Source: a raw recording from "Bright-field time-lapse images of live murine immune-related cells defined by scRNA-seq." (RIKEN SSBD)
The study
The depositors filmed single live mouse cells, then isolated them with an automated cell picker and profiled them by single-cell RNA sequencing, which gave each cell its type. One set covers three cell lines (T cell, leukemia, hematopoietic progenitor); the other covers primary blood CD4+ T, CD8+ T and B cells.

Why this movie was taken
It is one of many recordings in a collection linking label-free images to sequencing-defined cell type, and was not chosen for a particular event. It shows one cell typed as leukemia line, apparently imaged in a mixture of the three lines (inferred from the file name). Greyscale bright field, Nikon Ti2-E inverted microscope, 20x objective, one focal plane; brightness is optical contrast and depends on focus, not a reporter. 30 frames, 1 min apart, 0 to 29 min. The 32 x 32 µm crop was enlarged 4x to 400 x 400 px (0.08 µm per pixel), with fixed contrast and no averaging. It appears re-centred on the cell in each frame, so travel cannot be read and surroundings may shift. Any other cell in view is of unknown type. No treatment is recorded; medium, temperature and substrate are unknown.

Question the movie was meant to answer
What do the shape, outline and internal texture of this cell look like over 29 min, and do they change?

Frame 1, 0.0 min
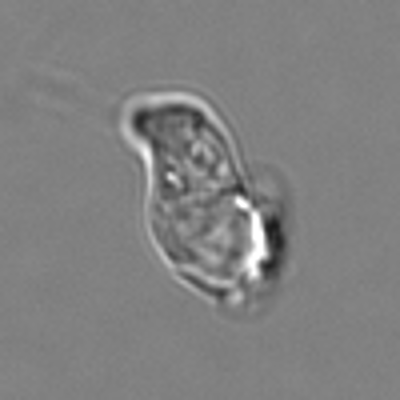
This is a single mouse leukemia-line cell, a white blood cell precursor with a large nucleus, a modest rim of cytoplasm and a thin actin cortex under the membrane. Nothing is labelled, so contrast comes from refractive index and focus. In leukocytes generally, actin polymerisation pushes out a front while myosin II contracts the cortex and rear; when these forces balance evenly, a suspended cell stays round. The recording asks whether this cell holds its shape, outline and internal texture over 29 min, before sequencing gives its identity.

The cell is already polarised: it is roughly 18 µm long and 8 µm wide, with a narrower, bent lobe at one end and a broad body at the other. The broad body probably holds the nucleus, a rounded, mottled region bounded by a partial dark line. Granules and vesicle-like bodies, perhaps mitochondria or endosomes, crowd the neck between that region and the lobe, whose tip is smoother and could be actin-rich cytoplasm excluding organelles. Beside the presumed nucleus, a strongly refractile flank with faint rounded margins may be blebs or cell surface raised out of focus, or attached material. The continuous outline suggests an intact cell. One frame cannot tell which end leads, or whether it is crawling.

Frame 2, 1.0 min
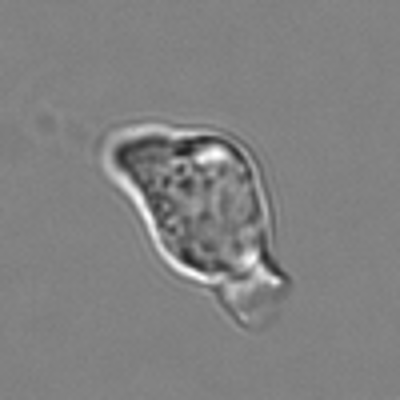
The cell is remodelling its cortex within a minute. It has shortened and filled out: the bent neck is gone, and the body is now a compact wedge roughly 9 µm across. At the broad end it now has a thin, organelle-free sheet about 5 µm long. The sheet's low contrast and angular corners fit an actin-supported lamella better than a bleb, which would usually be round. The refractile flank seen at the start is gone, so it was probably a raised fold or ruffle that has since flattened or moved, though loosely attached material isn't excluded.

The opposite lobe still tapers to a smooth tip, and granules now lie mostly between that lobe and the paler region that probably holds the nucleus. Fast amoeboid leukocytes keep the nucleus close behind the protruding front (PMC11094012), so the sheet may be the front and the lobe a uropod-like rear. That weakens my earlier suggestion of an actin-rich lobe tip. Although the view follows the cell, the faint fixed texture of the dish shows real displacement: the cell's centre shifted about 2 µm away from the sheet, so the sheet has not yet carried the cell forward and the direction remains a guess.

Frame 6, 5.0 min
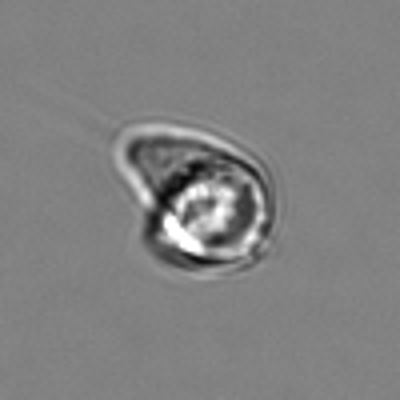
The cell has begun to crawl toward its broad end, and it shortens because the rear comes in faster than the front goes out. By 2 min the sheet has become ruffled, with short spikes, beside a second thin veil. At 3 min the broad edge is a thick refractile arc, and at 4 min a blunt, textured lobe bulges beyond the rounded region that probably holds the nucleus. Between 3 and 5 min the lobe tip advances about 10 µm over the dish while the opposite edge advances about 6 µm, leaving a shorter teardrop whose centre has moved about 8 µm. The individual protrusions are transient, but the front as a whole gains ground. Myosin II contraction probably retracts the rear and pushes the contents forward. This shows that the lobe was trailing.

The broad body now refracts strongly, hiding its granules, as expected if it has rounded up taller. The lobe's contrast barely changes, which argues against whole-field focus drift, though the bright ring need not be the nuclear envelope. Faint thin lines now run outward from the lobe tip, back along the path just taken; they are probably membrane tethers or retraction fibres.

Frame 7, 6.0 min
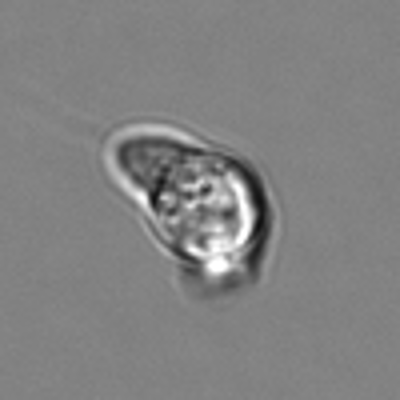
The cell has stopped advancing but has begun another protrusion at its broad end, so its compact shape at 5 min was not a lasting rounding-up. A low-contrast skirt, about 7 µm wide and 3 µm long, now extends beyond the body with an uneven edge and no clear granules. This fits a new actin-driven lamella. The small, intensely refractile spot at its base may be a folded ruffle or small bleb, though a vesicle would look similar.

Behind it, the body has narrowed slightly and the notch beside the lobe has smoothed out. The strong central ring has given way to mottled granules, with a bright rim left mainly along one side. The body has probably flattened somewhat, and the loss of the ring supports reading it as an effect of cell thickness rather than a nuclear envelope. The lobe still trails faint lines, and its tip stays within about 0.6 µm of where rear retraction left it, as if anchored. The polarity axis has therefore survived while the front renews itself.

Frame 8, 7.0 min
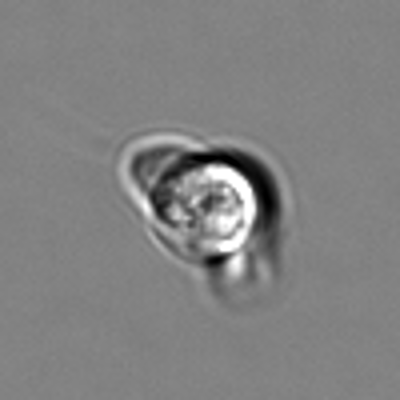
The cell is contracting its body again while keeping its front extended, so rounding up and protruding overlap. The broad body has drawn into a compact, nearly circular mass about 8–9 µm across, with its strongly refractile rim restored and a thick dark crescent along one flank. This fits a taller, rounder body, probably squeezed by cortical myosin II. The lobe stays crisp, which again argues against simple focus drift.

The low-contrast protrusion has narrowed to about 6 µm and reaches about 4 µm from the body. Its uneven edge is now rounded, and bright and dark streaks at its base suggest ruffles or folds. A bleb is harder to exclude with this outline.

The lobe looks shorter, and a curved border now separates it from the body, but its tip has not advanced over the dish. The body has therefore probably drawn back or risen over the lobe rather than the rear being pulled in. Faint lines still trail from the tip, so the rear pole persists and the cell is contracting almost on the spot.

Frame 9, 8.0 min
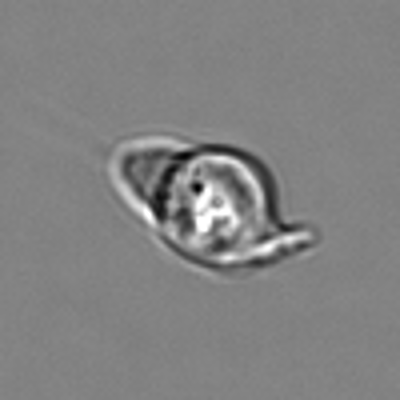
The cell has replaced its soft, rounded front with a narrow, stiff-looking protrusion aimed more to one side, while its body relaxes from the contraction seen at 7 min. The new projection extends about 4 µm past the body and is about 2 µm thick. Its bright, sharp ridge runs back along the flank, which fits an actin-rich sheet folded or seen nearly edge-on, and its shape argues against a round bleb. The earlier protrusion may have swept sideways and folded, or withdrawn as a new one grew; one-minute sampling cannot separate these.

The body's dark crescent and refractile rim have both thinned, so it has probably flattened somewhat as cortical tension eased. The granules now look rearranged, with a dark spot and a small ring beside a bright central patch. These could be vesicles or droplets, but changing cell height also alters how they refract. The lobe and its faint trailing lines persist, so the rear stays stable while the front redirects.

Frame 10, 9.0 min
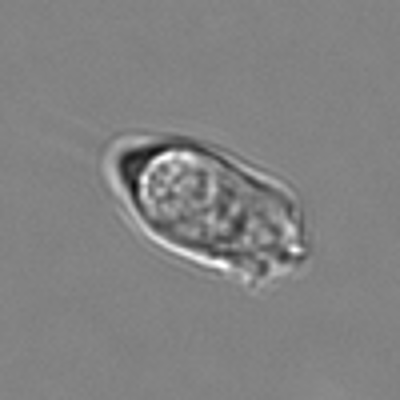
The cell has spread out of its compact shape into a flatter, elongated one, about 18 µm long and 8 µm wide, as cortical tension probably fell and cytoplasm filled the space up to where the ridge had reached. The dark crescent and central glare are gone, and granules are resolved along the body. The narrow ridge has given way to a broad, ragged edge with short points and a small refractile spot. This fits several small actin-rich ruffles or spikes better than one smooth bleb, although the ridge may have unfolded rather than withdrawn.

The tapered lobe has shrunk to a short, dark cap against a rounded, mottled region about 6 µm across, with granular cytoplasm ahead of it. Its tip has held its place on the dish to within about 1 µm since 5 min, so the rear has not retracted; the rounded region has moved back into the lobe instead. If that region is the nucleus, it now lies toward the rear, so my earlier placement of the nucleus toward the front was either wrong or only temporary; a thick part of the body could look similar. Faint lines still trail from the cap.

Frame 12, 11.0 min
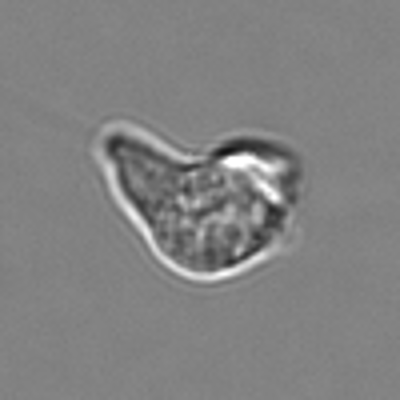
The cell has broken into a run, crawling away from its lobe at nearly 6 µm per minute. By 10 min its front had moved about 7 µm and its rear about 4 µm, stretching it to about 20 µm with a ragged front drawn into a blunt point beside a short refractile ridge. By 11 min the rear had caught up, advancing about 7 µm while the front gained 3–4 µm, and the cell had bent, notched on one flank and bulging on the other, to about 16 µm long and 12 µm across the body. This is a stretch-then-retract cycle; myosin II probably pulls in the rear, and uneven contraction could produce the bend.

The intensely refractile double ridge beyond the notch is probably a raised actin-rich ruffle or fold, like the flank seen at the start; a bleb seems less likely given its streaked form. Only a faint thin edge remains beside it.

The lobe has lengthened again, and the round mottled region has left it. If that was the nucleus, its rearward position was temporary and it has moved forward with the granules, though a change in thickness could mimic this. Faint lines trail from the tip back along the track, confirming the lobe as the rear.

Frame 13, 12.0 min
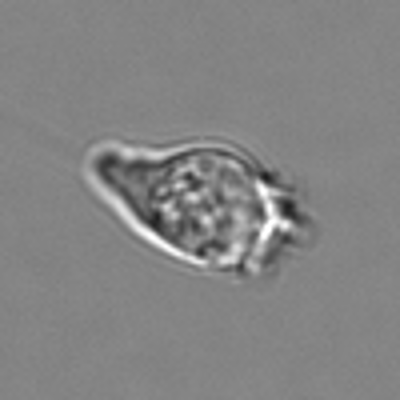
The cell has straightened out of its bend and kept running, adding about 4 µm on the same heading as the previous two minutes. The buckling at 11 min therefore did not steer it. The notch has opened into a smooth flank, and the body has narrowed to about 9 µm across as the cell lengthened to about 18 µm. The single thick fold has become a branched set of refractile ridges with short points, spanning about 7 µm squarely opposite the lobe. This fits several actin-rich ruffles rising or folding together; neutrophil-like cells build such interleaved sheets, which differ from spherical blebs (PMC5614560).

Granules now sit in the round body, ending abruptly at a nearly clear lobe about 4 µm long. Contraction at the neck may have squeezed them forward. A smoother, paler zone between them and the ruffles could be part of the nucleus, supporting its forward return, but local thickness could mimic it. Faint lines still trail from the lobe tip, which has followed by about 4 µm: the rear pole keeps its identity while it moves.

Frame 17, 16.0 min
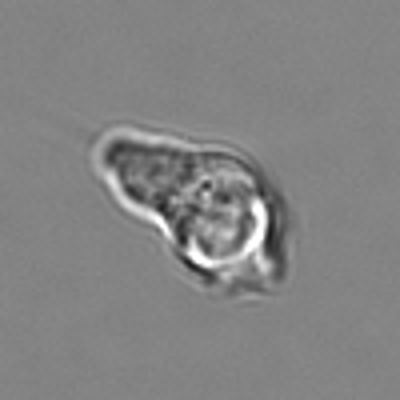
The cell has ended its run and is casting about, trying two protrusions at once and then turning its front toward one flank. Its centre gains only about 4 µm in these four minutes, and the rear tip creeps a similar distance. By 13 min it had flattened and stretched to about 19 µm with a squared, ruffled front. At 14 min that front was a thin, blunt-pointed veil, and a smooth, granule-containing lobe about 4 µm wide bulged from one flank, probably a competing pseudopod or a pressure-driven bulge. By 15 min the lobe had merged into the body and the veil had shrunk to a ruffled fringe. Now a new ruffled skirt angles toward that same flank, suggesting a steering bias, though one turn cannot prove it.

The front body has drawn into a roughly 7 µm refractile sphere behind a waist, consistent with renewed cortical contraction. Granules have refilled the broadened rear lobe, so their earlier forward shift was reversible. A rounded region of similar size was faintly outlined even in the flattened cell at 14 min, modestly supporting a nucleus lying forward of the lobe. Faint lines still trail from the rear tip.

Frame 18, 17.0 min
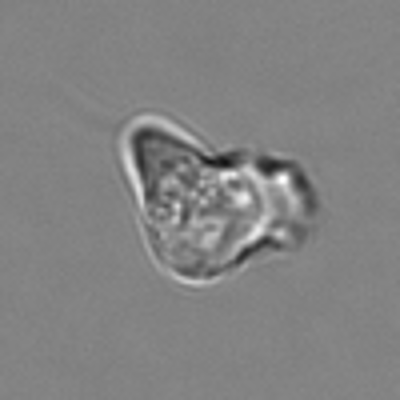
The cell has swung its front by roughly 50–60°, abandoning the previous skirt and pushing out on the other side of its long axis. This weakens the steering bias suggested at 16 min. The new protrusion is about 4–5 µm long and 6–8 µm across, separated from the body by notches and a curved border. Its thick edge and refractile patches suggest a raised, actin-rich ruffle, perhaps grown from the thin veil already on that flank. The trailing lines keep nearly the same direction and the lobe tip has not moved over the dish, so the front swung about an anchored rear rather than the whole cell rotating.

Behind it, the compact sphere has relaxed: its bright rim has faded, the waist has opened into a rounded bulge and granules are better resolved, consistent with flattening. The rear lobe now looks like a short wedge with a nearly clear tip and granules mostly further forward. Because its tip stayed put, the body has probably spread back beside it rather than the rear retracting. A smoother area in the bulge might be the nucleus shifted sideways, but thickness could mimic it.

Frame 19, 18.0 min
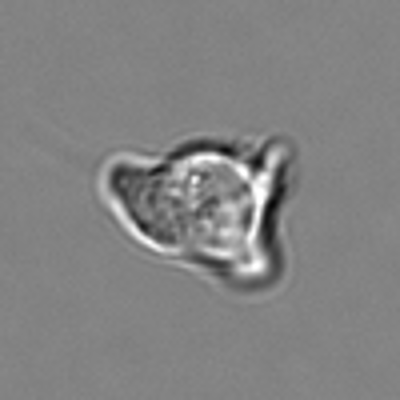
The cell has pulled its new front back against its body and contracted again, so the swing at 17 min has not yet become a lasting turn. The 4–5 µm protrusion is now a narrow, refractile ridge about 10 µm long, lying across the front, with a finger about 3 µm long at one end and a blunt, bright lobe at the other. The ridge is probably an actin-rich sheet that folded upright as it retracted. Its two ends could be competing protrusion sites, or simply the corners left by the fold.

Behind it, the front body has tightened into a dome about 8 µm across, regaining its bright rim and dark crescent, consistent with cortical myosin squeezing it taller. The flank bulge has gone and granules again fill the broadened rear lobe. A smoother patch now lies toward the opposite flank, which makes the sideways-nucleus reading at 17 min less secure. Faint lines still trail in nearly the same direction, so the rear pole persists.

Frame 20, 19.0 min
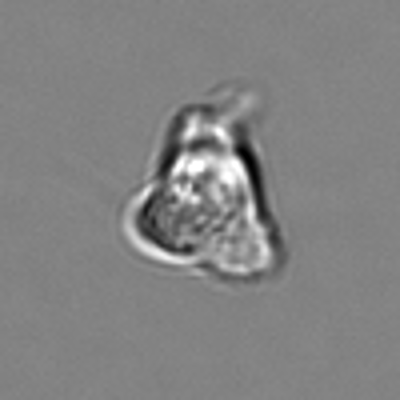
The cell has split its front into two diverging protrusions around a rear that has not moved, becoming roughly triangular, about 15 by 13 µm. The broad folded ridge has withdrawn by about 4 µm toward the body. One protrusion is a narrow, refractile projection about 4–5 µm wide with a blurred finger at its tip, probably an actin-rich ruffle lifting out of the focal plane. Its tip lies nearly 10 µm from the nearer end of the old ridge, so it is probably new growth rather than a leftover fold corner. The other is a low-contrast lobe of similar width that now contains granular texture, so cytoplasm has probably flowed into it, as in a pseudopod or pressure-driven bulge. The nearly straight flank between them may be under cortical tension.

The rear lobe has lost its taper and become a broad, rounded bulge, but its outer edge stays within about 1 µm of its place on the dish. The body has therefore probably slumped back into it as the old front withdrew, rather than the rear being pulled in. Very faint lines still reach toward it, so the rear pole probably persists. Neither front has yet won, and no distinct nucleus can be identified.

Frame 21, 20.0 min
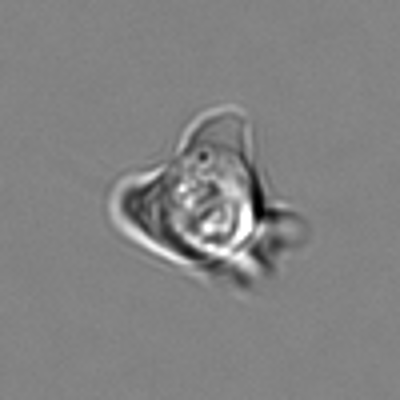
The cell still has two competing fronts, but they have swapped character. The raised, refractile ruffle has given way to a thin, clear sheet about 5–6 µm wide and 3–4 µm long. Its near-background contrast, corner and straight side favour an actin-supported lamella, perhaps the ruffle laid flat, though the smooth arc and the border at its base leave a bleb possible.

The other front has lost its granular lobe, so the cytoplasm that seemed to enter it at 19 min did not commit the cell to that direction. In its place are blurred, diverging projections, one about 3 µm long and rounded, probably ruffles or small lobes lifted out of focus.

The body between them has drawn into a refractile mass about 7–8 µm across, and the rear has regained its taper, so its rounding was transient. Renewed cortical contraction could explain both. A dark, haloed spot about 1 µm wide at the sheet's base could be a vesicle, droplet or macropinosome; its origin was not seen.

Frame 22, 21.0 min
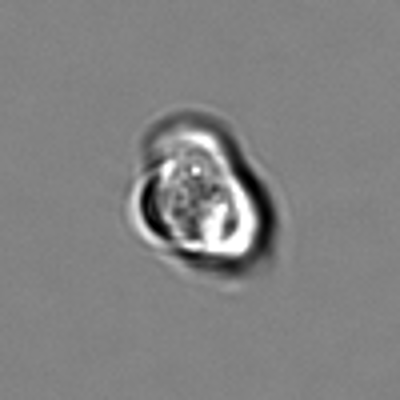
The cell has drawn its competing fronts back onto a rear that stays in place, and for the first time it shows neither a tapered lobe nor a thin protrusion. The clear sheet is now a thick, rounded cap and the blurred projections are gone, leaving a compact body about 13 by 11 µm, similar in area to the compact teardrop at 5 min. A broad dark border and intense inner glare now follow most of the outline, as expected if cortical myosin contraction has made the cell taller. Loss of adhesion under the fronts could do the same.

The former rear is a smooth, low bulge that keeps its crisp bright edge, and that edge lies within about 1 µm of where it was at 19 and 20 min. It probably remains attached low on the substrate while the rest lifts; a whole-field focus shift would not readily spare it. The dark haloed spot has probably become the bright spot at nearly the same place, which suggests that it changed height rather than content. Of the trailing lines, at most a short, faint stub remains, so the old rear is still anchored but its tethers are fading.

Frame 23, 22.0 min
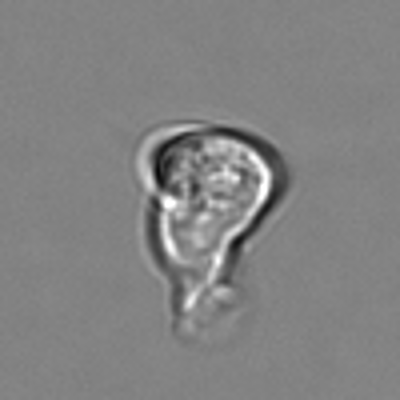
The cell has broken out of its rounded state and re-polarised within a minute, so the contraction at 21 min was transient. It is now pear-shaped, about 17–18 µm long: a broad, granular body tapers through a granule-poor neck into a narrow stalk with a faint, ragged veil about 5 µm across. The veil's low contrast and irregular edge fit a thin actin-rich sheet or ruffle on a stalk better than a bleb. The cell's centre has moved nearly 5 µm toward it, which suits a leading protrusion better than a retracting tail. It lies several micrometres from where either earlier front stood, so it is probably a new front rather than a regrown one.

The intense glare has thinned to a narrow rim and granules are resolved again, consistent with the body flattening as cortical tension eased. A smooth, crisp-edged bulge remains at the same spot on the dish as the former rear, and a short, faint line still runs out from it. The old rear has therefore survived the rounding as an anchor, while the new front sets off at a steep angle to the old axis. The compact bright spot can no longer be matched confidently.

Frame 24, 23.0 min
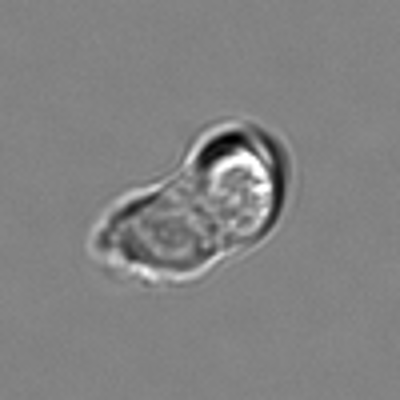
The cell has committed to a new direction, crawling about 6 µm toward a broad, granular lobe about 7 µm across, joined at a shallow waist to a rounded body. This reverses most of the heading of its earlier run. Contraction of the body probably helped drive cytoplasm into the lobe: the body has regained a thick dark crescent and intense inner glare, while the lobe stays low in contrast, as expected if it is flatter. A short refractile fringe lies at the lobe's far edge.

The long axis has turned by roughly 50°. The lobe's tip is about 14 µm from where the veil lay on the dish a minute earlier. The stalk could have swung and filled, or withdrawn as a new lobe grew from the neighbouring flank. Either way the lobe is the front, and the travel argues against a retracting tail.

A rounded, ringed region about 5 µm across in the lobe could be the nucleus moving forward, but optical rings could mimic this. The smooth flank bulge has gone and no trailing lines remain, even where they lay before, so the old rear has probably let go. The compact round body is now the trailing end.

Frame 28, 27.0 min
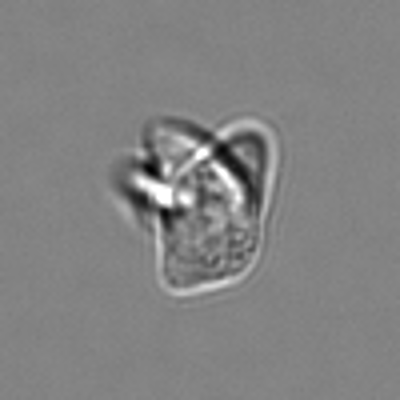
The cell has crawled nearly 20 µm behind its new front, slowing from about 7 to 2 µm per minute, and has now thrown up large folds beside its rear. By 24 min the waist had opened into a flatter capsule about 18 µm long, and the compact end's dark crescent had shrunk. By 25 min that end was a granule-poor knob behind a round body with a ragged opposite edge. The knob trails the motion, so it is probably a new uropod.

By 26 min the body had become a wedge, and the front had narrowed to a ruffled projection about 4–5 µm long, angled to one side. Now that side is smooth and blunt and reaches as far over the dish as the projection did, so cytoplasm has probably filled it. Refractile ridges rise where the wedge's other front corner had been, beside an arched fold. They are probably actin-rich ruffles or a corner of the cell lifted as the front changed sides, though raised blebs are possible. The smooth lobe persists behind a dark crescent, so the rear pole probably survives. The nucleus-like rings vanished by 25 min, leaving its position unknown.

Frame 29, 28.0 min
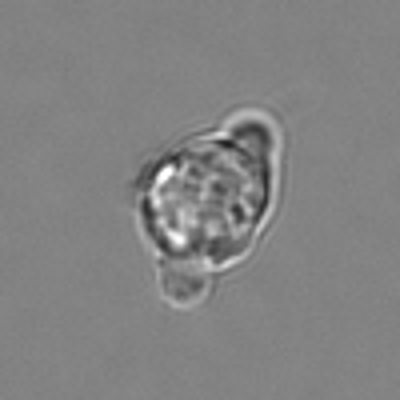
The cell has nearly stopped, drawing its folds and blunt front into a rounded body about 10 µm across while keeping a smaller protrusion at each end. Renewed cortical contraction probably gathered the body, as its nearly circular outline and partial dark border suggest. Granules remain resolved and glare is confined to two patches on one flank, so it is less strongly refractile than at 21 min. The arched fold and ridges have collapsed to a thin edge and a faint smudge. Such rapid loss suits ruffles folding back, but raised blebs could also be reabsorbed.

At the former front, a low-contrast lobe about 4 µm wide and 3–4 µm long projects from one corner. It reaches about 1.5 µm beyond the previous front edge, so at least part of it is new; its smooth, round tip leaves either a pseudopod or a bleb possible. The opposite smooth lobe looks shorter, but its tip holds its place on the dish and a short, faint line now runs outward from it, as from the earlier rear. This supports an anchored rear pole. No distinct nucleus stands out from the mottled interior.

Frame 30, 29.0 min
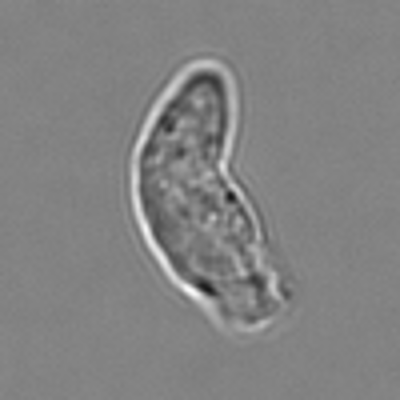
The cell has sprung out of its rounded state into the longest shape of the movie, about 21–22 µm by 8 µm, and moved nearly 7 µm in one minute, as cortical tension probably fell and it flattened. The glare is gone and granules are spread along the body. The smooth lobe at the rear is now a broad, blunt end about 7 µm wide that has refilled with granules, as at 16 min. A notch on one flank and a bowed opposite side show the cell is bent.

The other end is a low-contrast, ragged edge with short points, fitting an actin-rich, ruffled front; it leads the motion. It lies about 10 µm from the round lobe of 28 min, whose site is now on the bowed flank, so the two may be separate protrusions. A faint arc behind the front could bound the nucleus, but this is insecure.

Over 29 min, then, the cell repeatedly protruded, contracted and re-polarised within a minute or two, and its apparent texture largely followed its thickness. It crawled in bursts, turned back sharply once and ended about 30 µm from its start. Its outline stayed continuous, with no sign of lysis or division.

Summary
This leukemia-line cell crawls like an amoeboid leukocyte: actin probably pushes out ruffles and thin sheets while myosin II tightens the cortex and pulls in the rear. The view follows the cell, but the fixed texture of the dish shows that it travelled, ending about 30 µm from its start. It began polarised, about 18 µm long, with a tapered lobe opposite a broad body. It crawled away from the lobe in two bursts, about 8 µm at 3–5 min and 16 µm at 9–12 min, so the lobe was the rear. Between bursts the lobe tip held still (5–9 and 16–20 min) while the front kept rebuilding: a narrow ridge at 8 min, a 50–60° swing at 17 min, two rival fronts at 19 min. At 21 min the fronts collapsed onto the anchored rear, leaving a compact body about 13 by 11 µm. It re-polarised at 22 min, turned by roughly 130° and crawled back over 22–26 min with a new rear knob. It paused, partly rounded, at 28 min, then stretched to 21–22 µm and moved nearly 7 µm at 29 min.

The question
The movie answers this clearly for shape and outline, and partly for texture. Shape changed within single minutes, from elongated (0, 9, 29 min) to compact (5, 7, 21 min). The outline stayed continuous but alternated between smooth flanks, ragged ruffles (9, 12, 29 min) and thick refractile folds (0, 11, 27 min). The interior looked mottled and granular when the cell was extended (10, 29 min), but glare and dark crescents masked it during compaction (8, 21 min). Much of this change probably reflects thickness, so lasting changes in organelle content cannot be judged. No nucleus was securely identified. Two other recordings of this line also show ruffled cells with a rear lobe trailing threads, while one T-line cell stays round and nearly still; so few cells cannot show which features distinguish the line.

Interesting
1. The rear behaved as an anchor that let go. Its edge stayed within 1–2 µm on the dish from 16 to 22 min, through full compaction, with faint trailing lines thinning to a stub; at 23 min lines and bulge were gone and the cell had turned back. In neutrophil-like cells, myosin II keeps a strong rear resistant to reorientation (PMC8595366), so loss of the rear may have permitted the turn. Confidence is high for the sequence, low for the mechanism. A membrane dye with labelled myosin II and integrins would test it.

2. Travel came in bursts that followed compaction or stalling (9, 21 and 28 min), and shortening often came from the rear catching up (5, 11 min) rather than the front withdrawing. Contraction may help load new fronts. Confidence is moderate to high for the pattern, low for causation. Actin and myosin reporters at intervals of seconds, with Arp2/3 or myosin inhibitors, would separate pushing from squeezing.

3. Granules emptied from the lobe at 12 min, near the end of a run, then refilled it by 16 min as the cell stalled. Reversible cytoplasmic flow could explain this; confidence is low to moderate because thickness alters contrast. Labelled nucleus and mitochondria in confocal z-stacks would decide.

